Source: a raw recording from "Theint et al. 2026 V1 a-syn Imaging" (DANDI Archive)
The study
Lewy body dementias involve alpha-synuclein aggregates in cortical neurons and impaired visual perception. The authors inject primary visual cortex (V1) of Thy1-jRGECO1a mice with alpha-synuclein pre-formed fibrils, which seed aggregates, or a control solution, and image the awake, head-fixed mice through a cranial window over the following months, to test how this pathology affects spontaneous and visually evoked activity.

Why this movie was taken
It is one of many recordings in the collection, showing spontaneous activity before a black screen 4 months after injection. The file does not say whether this mouse received fibrils or control. Two-photon imaging, upper layers of V1. Left: fluorescence of jRGECO1a, a red calcium indicator that brightens in neurons and their processes when they fire; it does not report aggregates. Right: same field, dF/F against each pixel's 30th percentile in the clip, black 0% to white +60%; faint flickering grain is photon noise. Pixels 1.1 µm. 150 frames, 0 to 59.6 s, 0.4 s apart, each averaging 4 raw frames (10 Hz), so fast events are blurred; an excerpt of a 3000-frame recording. Frames were rigidly aligned; motion in depth and bleaching are uncorrected. No stimulus events are listed.

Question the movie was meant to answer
Which cells or processes, if any, change in brightness without a visual stimulus, when, how often, and separately or together?

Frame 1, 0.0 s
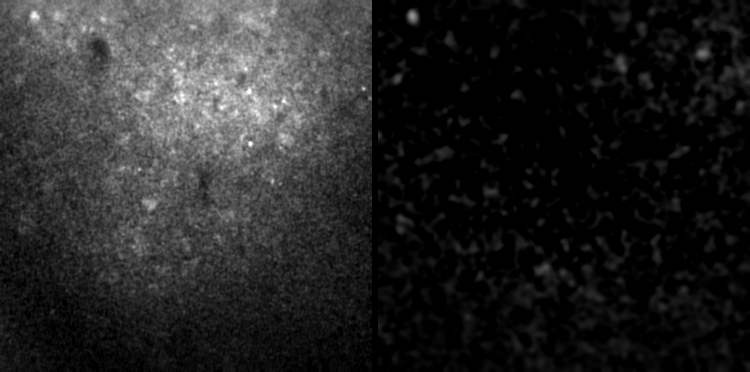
This is the upper cortex of V1 in an awake mouse, where Thy1 typically drives expression mainly in excitatory pyramidal neurons. When such a neuron spikes, voltage-gated channels admit calcium, jRGECO1a binds it and brightens, and pumps and buffers then restore rest over a fraction of a second to seconds. Most of the diffuse glow is probably neuropil, the felt of dendrites and axons between somata; a few rounded bright bodies look like labelled cell bodies, while the dark gaps are probably blood vessels. The tiny sharp points could be processes cut in cross-section or autofluorescent granules, and only changes over time could show they are active.

Before a black screen, firing should come mostly from recurrent cortical input, thalamic drive and arousal. The experiment asks whether alpha-synuclein seeding alters that ongoing activity, but this mouse's treatment is unknown and aggregates are invisible here.

At the start, the network is mostly quiet. One soma-sized body, beyond the large presumed vessel near the field's corner, stands clearly above its own baseline, so it has probably fired recently. A fainter patch on the opposite side may be another active cell. The remaining flecks are scattered like photon noise, with no sign of a shared neuropil rise.

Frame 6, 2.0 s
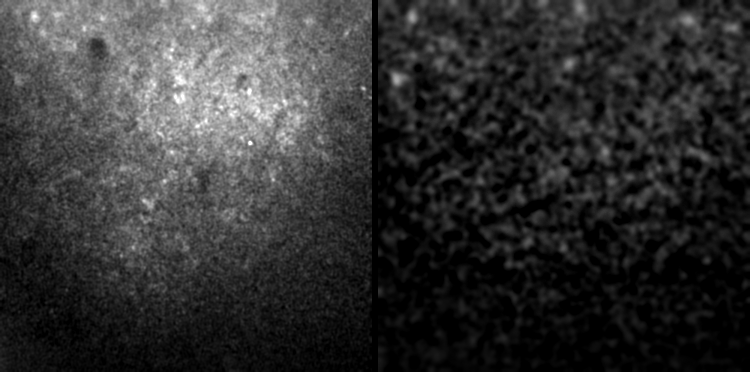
The network shifts from isolated cell firing toward a weak, widespread rise. The corner soma brightens further at 0.4 s and stays high at 0.8 s, so it was early in a burst at the start. A second soma-sized body, about 75 µm away beside the presumed vessel, joins at 0.8 s, when the first is already high. Both are near baseline by 1.2 s, as expected if each burst was short and calcium was cleared quickly; the overlap could reflect shared input or chance.

From 1.6 to 2.0 s, the diffuse signal rises over the upper and middle field, reaching about 6% above its typical level in the upper field, with a few weak soma-sized spots at 1.6 s. Summed calcium entry into many dendrites and axons, as in recurrent drive or a change of arousal, could produce this. The presumed vessel keeps its contrast and the sharp points keep their brightness without clear transients, so a large shift of the tissue is unlikely, though a small one in depth cannot be excluded.

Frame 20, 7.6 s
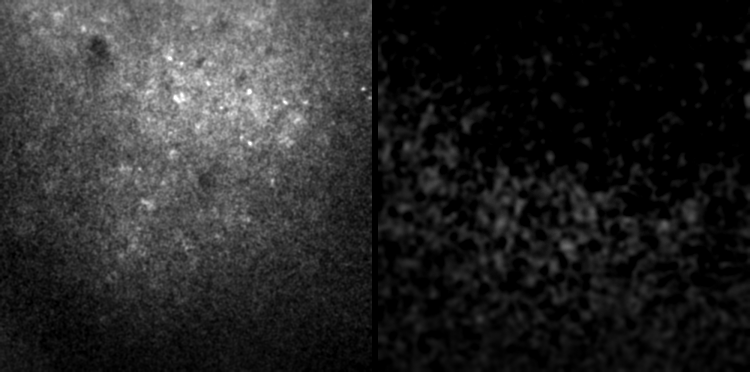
Different neurons fire in turn, sparsely, with two brief shared rises rather than one synchronized population. At 2.8 s a soma in the lower middle of the field brightens, with a fainter pair of spots about 20 µm apart that could be a short process or two neighbouring cells. These have faded by 4.0 s, when about five well-separated somata are up while neuropil is about 6% above its typical level, which suggests shared drive. From 4.4 to 5.2 s one cell near the corner beyond the presumed vessel stays strongly raised while the diffuse signal is low, so a cell can fire without a widespread rise. At 6.8 s a soma on the right flank peaks with several weaker ones and another diffuse rise of similar size.

The last cells are still raised at 7.2 s and near baseline by 7.6 s, as expected if calcium is cleared after short bursts. At 7.6 s the neuropil of the upper field falls about 6% below its typical level while the lower field is slightly raised. The sharp points and presumed vessel keep their usual contrast, so withdrawn drive in the strongly labelled upper neuropil explains this at least as well as a changed focal plane, although a small shift remains possible.

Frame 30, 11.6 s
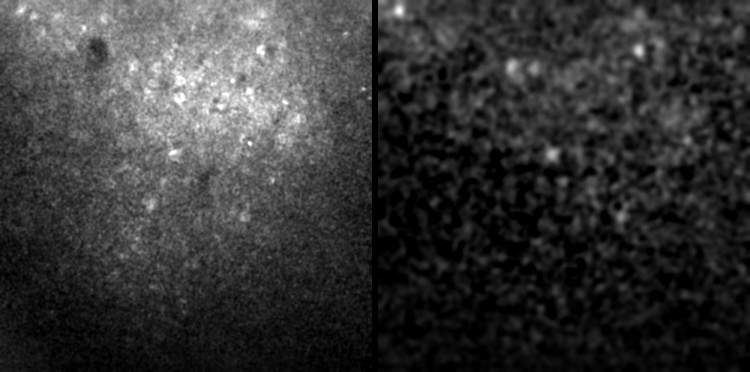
The network goes from paired firing through a lull with one diffuse rise to a co-activation of several cells and upper neuropil. At 8.4 s two well-separated somata, one in the upper field and one in the lower field, are up together with little diffuse rise; the lower one was already active at 6.8 to 7.2 s, so it is firing repeatedly. By 8.8 s the first is faint and the second near baseline. At 10.0 s neuropil rises about 5% with only weak cell-sized spots, and at 10.8 s almost no cell stands out.

At 11.6 s at least five somata are up at once, including one in the corner beyond the presumed vessel, while neuropil in the upper field reaches about 8% above its typical level, slightly more than at 6.8 s. Both 8.4 s cells return, more weakly. Their repeated pairing hints at shared input, though two coincidences could be chance. Recurrent or arousal-related drive probably recruits these cells and the surrounding neuropil. The sharp points stay about as bright as usual, so tissue movement is unlikely to have produced the diffuse rise or the distinct somatic peaks.

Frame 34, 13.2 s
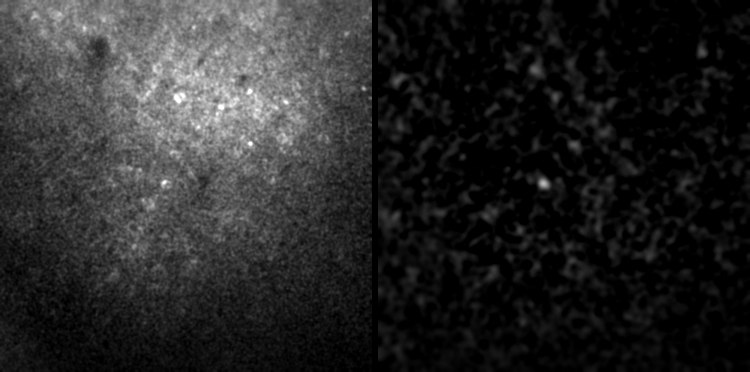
The co-activation peaks at 12.0 s and then collapses, leaving one neuron active. Its soma, in the middle of the field, is near baseline at 11.6 s, jumps about 70% above its baseline at 12.0 s, then fades to roughly half that and is still raised at 13.2 s. That fast rise and slow, uneven fall fits a spike burst followed by calcium clearance, probably prolonged by further spikes. The lower-field soma of the 8.4 s pair, only faint at 11.6 s, also flares at 12.0 s but is down to about a quarter by 12.4 s, so it probably fired more briefly.

Membership changes within the event: the adjacent upper-field pair and corner cell fade as these two rise, while one upper soma spans both moments. The diffuse signal spreads into the lower field at 12.0 s, then falls, consistent with brief shared drive reaching cells at slightly different times. By 13.2 s the upper neuropil is slightly below its typical level while the sharp points look as usual, so the quiet most likely reflects the end of that drive.

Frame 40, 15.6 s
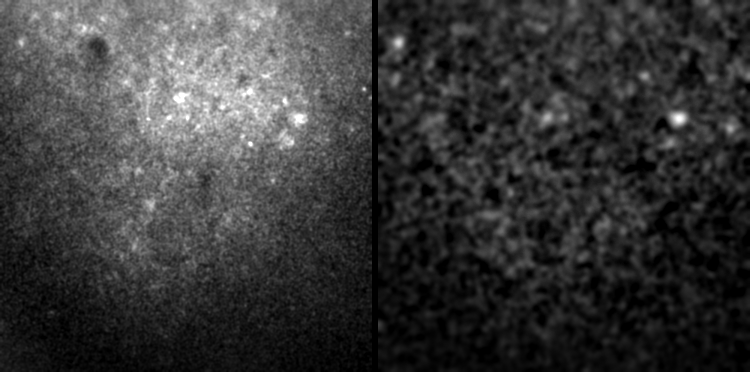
Firing passes from neuron to neuron, then the network moves into another broad rise. The mid-field soma from 12.0 s is still raised at 13.6 s and near baseline by 14.0 to 14.4 s, a long tail that fits a burst with continued spiking or slow calcium clearance. An upper right-flank soma peaks at 13.6 s, when the diffuse signal is very low, again showing firing without a shared rise.

A central soma, faint at 14.0 s, flares at 14.4 s with a weaker neighbour and is nearly gone by 14.8 s, as neuropil also falls. In other V1 recordings jRGECO1a signals halve in about 0.4 s (PMC4846379), so a short burst can largely vanish within a frame or two. A soma above it is then up at 14.8 and 15.2 s.

A lower right-flank cell starts at 15.2 s and is strongest at 15.6 s, when a corner cell beyond the presumed vessel also lights up and neuropil brightens widely, about 8% above its typical level. Recurrent or arousal drive could explain this co-activation. The weak central patches at 15.6 s are less certain.

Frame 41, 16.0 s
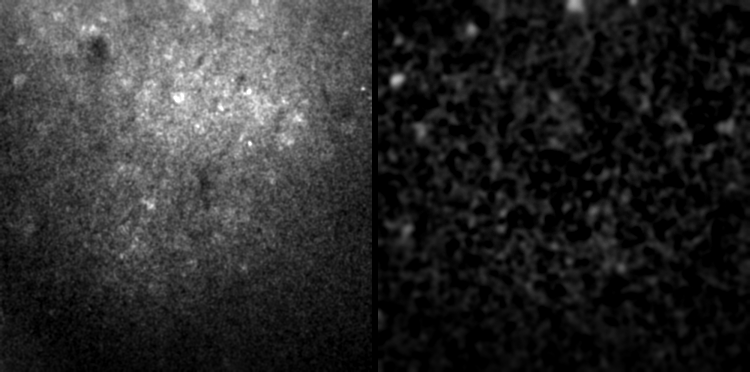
The broad rise ends within one 0.4 s step, and firing appears to shift to a few cells at the margins of the field. The lower right-flank soma, the strongest signal at 15.6 s, falls to about a quarter of its peak, the corner cell fades, and neuropil drops from about 8% above its typical level to near that level. Withdrawal of a brief shared drive would lower all of these together. In other V1 recordings jRGECO1a signals halve in about 0.4 s (PMC4846379), so the soma's fall is at the fast end of what calcium clearance allows after a short burst; the mid-field soma's slower fade after 12.0 s then suggests longer spiking. The sharp points and presumed vessel do not change clearly at this step, so tissue movement is not needed to explain it.

Against this low background, a soma near the corner cell, beyond the presumed vessel, becomes distinct, and another body brightens at the upper edge. Both probably fired as the shared rise ended, though tissue shifting into view could mimic this at the edge. A weaker spot on the vessel's rim is still less certain.

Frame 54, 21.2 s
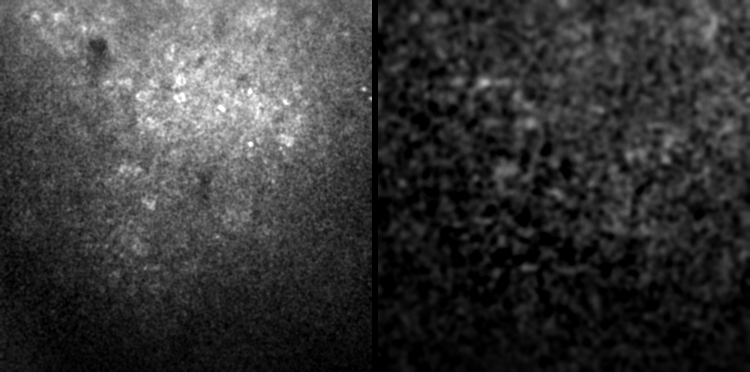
Firing continues as a relay among a few cells, then gives way to a field-wide neuropil rise with few distinct active somata. The corner-side soma beyond the presumed vessel is still bright at 16.8 s, supporting real firing, while the upper-edge body has faded and several weaker cells join. By 17.6 s these have mostly faded; the lower-field soma that fired at 8.4 and 12.0 s is up again, and fires once more at 18.8 s. An upper-field soma also starts to brighten at 17.6 s, stays up at 18.4 s, and is near baseline by 19.6 s.

At 19.6 s two somata near it, about 45 µm apart, are active together with weaker right-flank cells and a mild neuropil rise, suggesting shared drive. The field is almost silent at 20.4 s.

By 21.2 s, neuropil brightens across the upper and right field, up to about 11% above its typical level, while somata rise only weakly. Input arriving on axons and dendrites without much local spiking could do this. Some signals are streaked sideways, so the brain jolted briefly during this frame, but the sharp points and presumed vessel keep nearly their usual contrast, which makes movement a weaker explanation for the rise itself.

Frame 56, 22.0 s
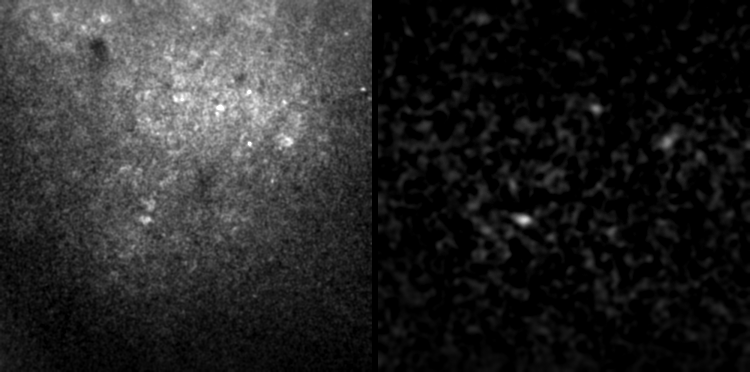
The network again shifts from a diffuse rise to firing in a few separate cells. The neuropil signal, still raised over much of the upper field at 21.6 s, drops almost everywhere by 22.0 s. Brief shared input ending would do this, and the sharp points and labelled somata keep their usual contrast across the step, so movement in depth is not needed to explain the fall.

Three cell-sized spots stand out at 22.0 s. A central soma and a right-flank patch, faint at 21.2 s, are clearer at 21.6 s and remain up while the neuropil falls, so the somatic signal outlasts the diffuse one, as expected for neurons that spiked during the rise and are still clearing calcium or firing. The strongest, a lower-middle body, appears only at 22.0 s beside a labelled soma that shows no comparable rise. This fits a fresh burst in one neuron, although with a single frame a body moving into focus cannot be excluded.

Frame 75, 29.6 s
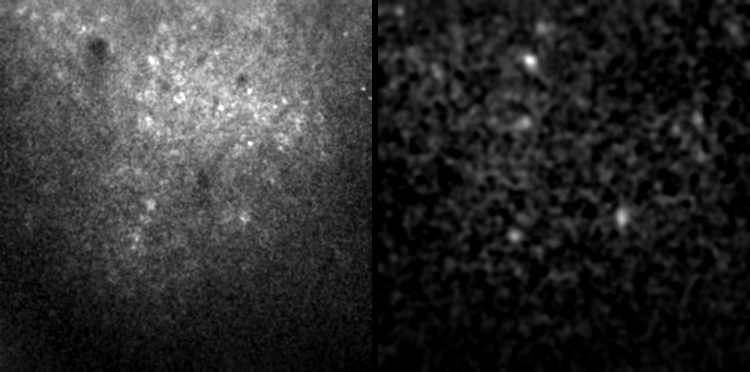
The network falls nearly silent, then builds through two rounds of partly shared firing. The three cells active at 22.0 s are near baseline by 23.2 s. At 24.8 s two somata, one near the presumed vessel and one in the lower middle, are up together over quiet neuropil. At 25.6 s, two upper-field somata rise while neuropil brightens over the right flank without a clearly dominant soma there, as expected if axonal and dendritic input outweighs local spiking.

By 27.2 s, at least five separate somata are active over a mild diffuse rise, including a central cell and the lower-field cell that fired at 8.4, 12.0 and 17.6 s. Another central soma flares at 27.6 s, just after the neuropil has fallen. Most fade by 28.4 s, but the lower-field cell remains raised and strengthens again at 29.6 s, which suggests repeated or sustained spiking rather than one decaying transient. At 29.6 s a strong upper signal peaks about 8 µm from one of the 25.6 s spots, so it could be the same cell or a neighbour; the other 25.6 s site is weakly up, alongside two new cells. Shared input is probably re-engaging some members while changing others.

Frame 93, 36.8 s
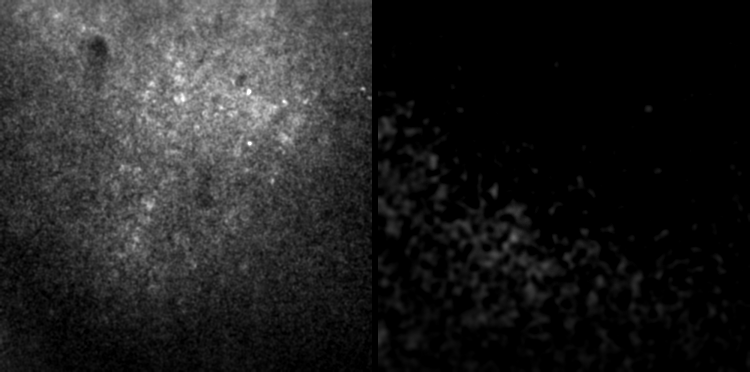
Firing moves through changing groups of neurons into one strong shared rise, and then the neuropil signal collapses. The lower-field cell, active since 27.2 s, reaches its strongest level at 30.0 to 30.4 s, probably from sustained spiking. By 30.8 s it is only faintly raised and a lower-middle cell is bright, along with bodies at the upper edge. At 31.2 s at least five scattered cells are up while neuropil is low, including a row at the lower left, and almost nothing stands out at 32.0 s. At 32.8 and 33.2 s two upper-field somata about 45 µm apart and a weaker central one are active, which suggests shared input but could be chance.

At 34.0 s upper neuropil climbs about 10% above its typical level while one upper soma fires very strongly and weaker ones join, so shared input recruits cells unequally. Neuropil stays mildly raised at 34.4 and 35.6 s with few strong somata, and the lower-field cell is weakly up again at 35.6 s.

At 36.8 s the upper and right field falls about 12% below its typical level, the deepest dip so far, while the lower left stays level. The sharp points and presumed vessel keep nearly their usual contrast, so withdrawn drive is plausible, but the fall is steep enough that a small focal shift cannot be excluded.

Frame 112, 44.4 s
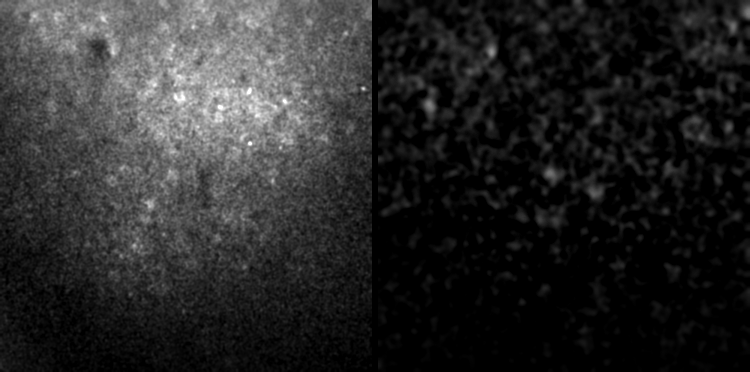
Firing returns as a relay of separate neurons, led by two strong, repeated or prolonged bursts. A lower-middle soma, active earlier at 22.0 and 30.8 s, fires at 37.2 to 37.6 s, drops by 38.0 s and flares again at 38.8 s, while the labelled soma beside it barely changes, so this is cell-specific firing in two bursts. A soma left of centre peaks at 37.6 s and fades at 38.0 s, with a faint streak below it that could be its dendrite or noise. At 40.8 s the mid-field soma that burst at 12.0 s brightens again, more weakly. A lower-left soma, faint at 39.2 s, climbs to a plateau at 41.2 to 42.4 s and is gone by 43.2 s, suggesting repeated spikes.

The upper-field soma that fired at 34.0 s gives one of the strongest signals from 41.6 to 42.4 s and remains raised at 43.2 s, although neuropil has dropped about 8% below its typical level at 42.8 s. Its labelled neighbour shows no comparable rise, so this firing too is largely cell-specific. It is near baseline by 44.4 s, when upper neuropil returns to about its typical level with a few weak somata, as shared input probably begins to recover.

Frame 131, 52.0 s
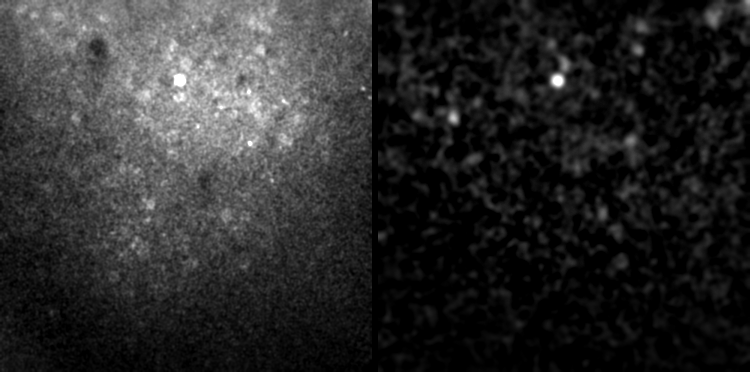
The network swings from a broad rise into a burst of several cells, through near silence, to strong firing in single neurons. At 44.8 to 45.2 s neuropil climbs about 7% above its typical level with a few moderately active somata. At 46.0 to 46.4 s the neuropil has already fallen back, yet a central soma, a left-flank soma and one near the corner flare strongly together. Shared input that pushed these cells to spike, with spiking outlasting the input, could do this. The left-flank soma flares again at 47.2 s, and by 48.4 s the upper neuropil is about 9% below its typical level while the lower field is nearly unchanged, a lull in which almost no cell stands out.

The mid-field soma fires weakly at 49.6 s. From 50.0 s a lower-middle soma builds to a strong signal that holds from 50.8 to 51.6 s, and by 52.0 s only a faint trace remains, so it probably spiked for over a second. At 51.2 s two far-apart somata flare beside it. The upper soma that burst at 42.0 s then rises from near baseline at 51.6 s and is still at its peak at 52.0 s, probably from several closely spaced spikes. The labelled cell beside it barely changes, so refocusing is an unlikely cause. Weaker somata on both sides are also up, hinting at shared input recruiting neurons very unequally.

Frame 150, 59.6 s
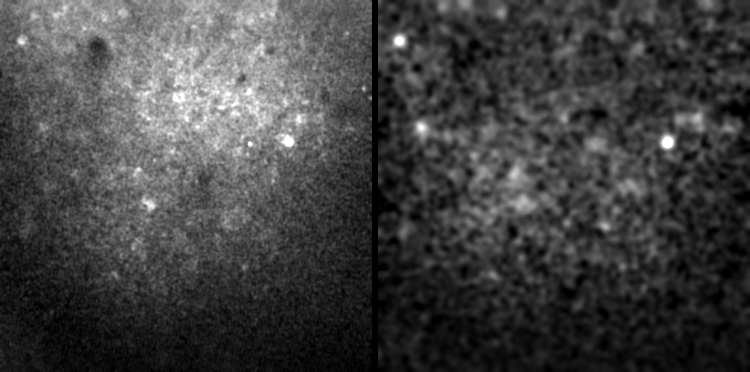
The network fires one or a few cells at a time between two broad rises, the last among its largest. At 52.4 s the upper soma from 52.0 s is fading while about five others join a neuropil rise. It is near baseline by 53.2 s, when a soma below it begins firing until 54.0 s, and little stands out at 54.4 s. At 54.8 s neuropil jumps about 8% above its typical level and one right-flank soma gives one of the strongest signals here, lasting into 55.2 s. The corner soma that opened the recording then fires again from 55.6 to 56.4 s, and at 57.2 s the lower-middle cell of 50.8 s returns, its crescent shape fitting calcium signal around a dim nucleus. At 58.4 s only two weaker cells stand out.

Neuropil climbs again at 59.2 s and by 59.6 s is about 10% above its typical level across upper and middle field, while three far-apart somata, on both flanks and near the corner, fire strongly with a few weaker ones. Recurrent or arousal-related drive probably reaches many processes but makes few cells spike hard. The sharp points keep their usual contrast, so a large tissue shift does not explain the rise.

Over this minute, most somatic events are brief and sparse, with intermittent shared rises. Nothing here reveals whether fibrils were injected.

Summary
Pyramidal neurons in upper V1 probably remain active without visual input through recurrent cortical, thalamic and arousal-related drive. Spiking admits calcium, jRGECO1a brightens, and clearance restores baseline. Here most cells stay near baseline while a changing few fire.

A soma near the corner is active at 0.0 to 0.8 s, then different cells take turns, with shared rises at 4.0 and 6.8 s. At 11.6 to 12.0 s several somata and neuropil rise together; one mid-field soma then fades over more than a second. Another shared rise peaks at 15.6 s and largely ends by 16.0 s. Partly shared firing returns at 27.2, 34.0, 44.8 to 46.4, 52.4 and 59.6 s. Strong single-cell bursts occur at 30.4, 38.8, 42.0, 50.8, 52.0 and 54.8 s.

Neuropil mostly fluctuates within about 10% of its typical level, more in the upper field than the lower. Its dips at 7.6, 36.8 and 48.4 s share this uneven pattern. The sharp points and presumed vessel keep nearly their usual contrast throughout, so large tissue shifts are unlikely and much of this is probably real activity; small movements in depth, especially at 36.8 s, are not excluded.

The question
Yes, in large part. Roughly 70 soma-sized sites clearly brighten at least once without a listed stimulus, about half of them more than once, usually for one or two frames. A typical frame holds one clear site; about a third hold none, and no frame exceeds five by this strict measure. Some cells fire over quiet neuropil (4.8, 13.6, 38.8 s); others overlap in changing groups (11.6, 27.2, 46.0, 59.6 s). Overlap is greater than expected from independent timing, and active sites are about three times as common when neuropil is in its highest fifth as in its lowest. The most active cell, in the lower field, fires at 6.8 to 8.4, 12.0, 17.6, 18.8, 27.2 to 30.4 and, weakly, 35.6 s; the corner soma of the first second returns at 50.4 and 55.6 s. Neuropil rises at 2.0, 6.8, 11.6, 15.6, 21.2, 34.0, 45.2, 54.8 and 59.6 s, among others. Individual processes are not resolved with confidence: one spot of the pair at 2.8 s lies on a soma that fires later. True rates need the 10 Hz recording, brightest signals are clipped, and treatment cannot be inferred.

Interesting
1. Neuropil and somata are coupled, but loosely: active sites increase with neuropil overall, yet neuropil brightens with only weak somata at 21.2 s, and somata fire over quiet neuropil at 4.8, 13.6 and 46.0 s. In other work on V1, neuropil fluctuations are coherent over at least 200 µm and much more correlated than those of individual cells (PMC5519560). Shared axonal and dendritic input may therefore drive few local spikes. Confidence is moderate. In darkness, excitatory V1 cells were largely unresponsive to locomotion (PMC5030095), so arousal is not the only candidate. Recording running and pupil size, with a calcium-insensitive fluorophore to track movement, would test this.

2. Transients differ in duration: the mid-field soma stays raised from 12.0 to 13.6 s, whereas the lower-field soma that flares with it falls to a quarter in 0.4 s. In other V1 recordings jRGECO1a signals halve in about 0.4 s (PMC4846379), so the long one probably reflects continued spiking, though slower calcium clearance is possible. Confidence is moderate. Event-aligned traces at 10 Hz, then targeted electrical recording, would separate these.

3. Several sharp points show no clear transients at any time. In other work jRGECO1a accumulates as non-responsive fluorescence in lysosomes (PMC4846379), including in Thy1-jRGECO1a mice (PMC6181368); autofluorescent lipofuscin is another possibility. They are probably not active boutons, but their identity is a guess. Spectral imaging and LAMP1 staining would test it.

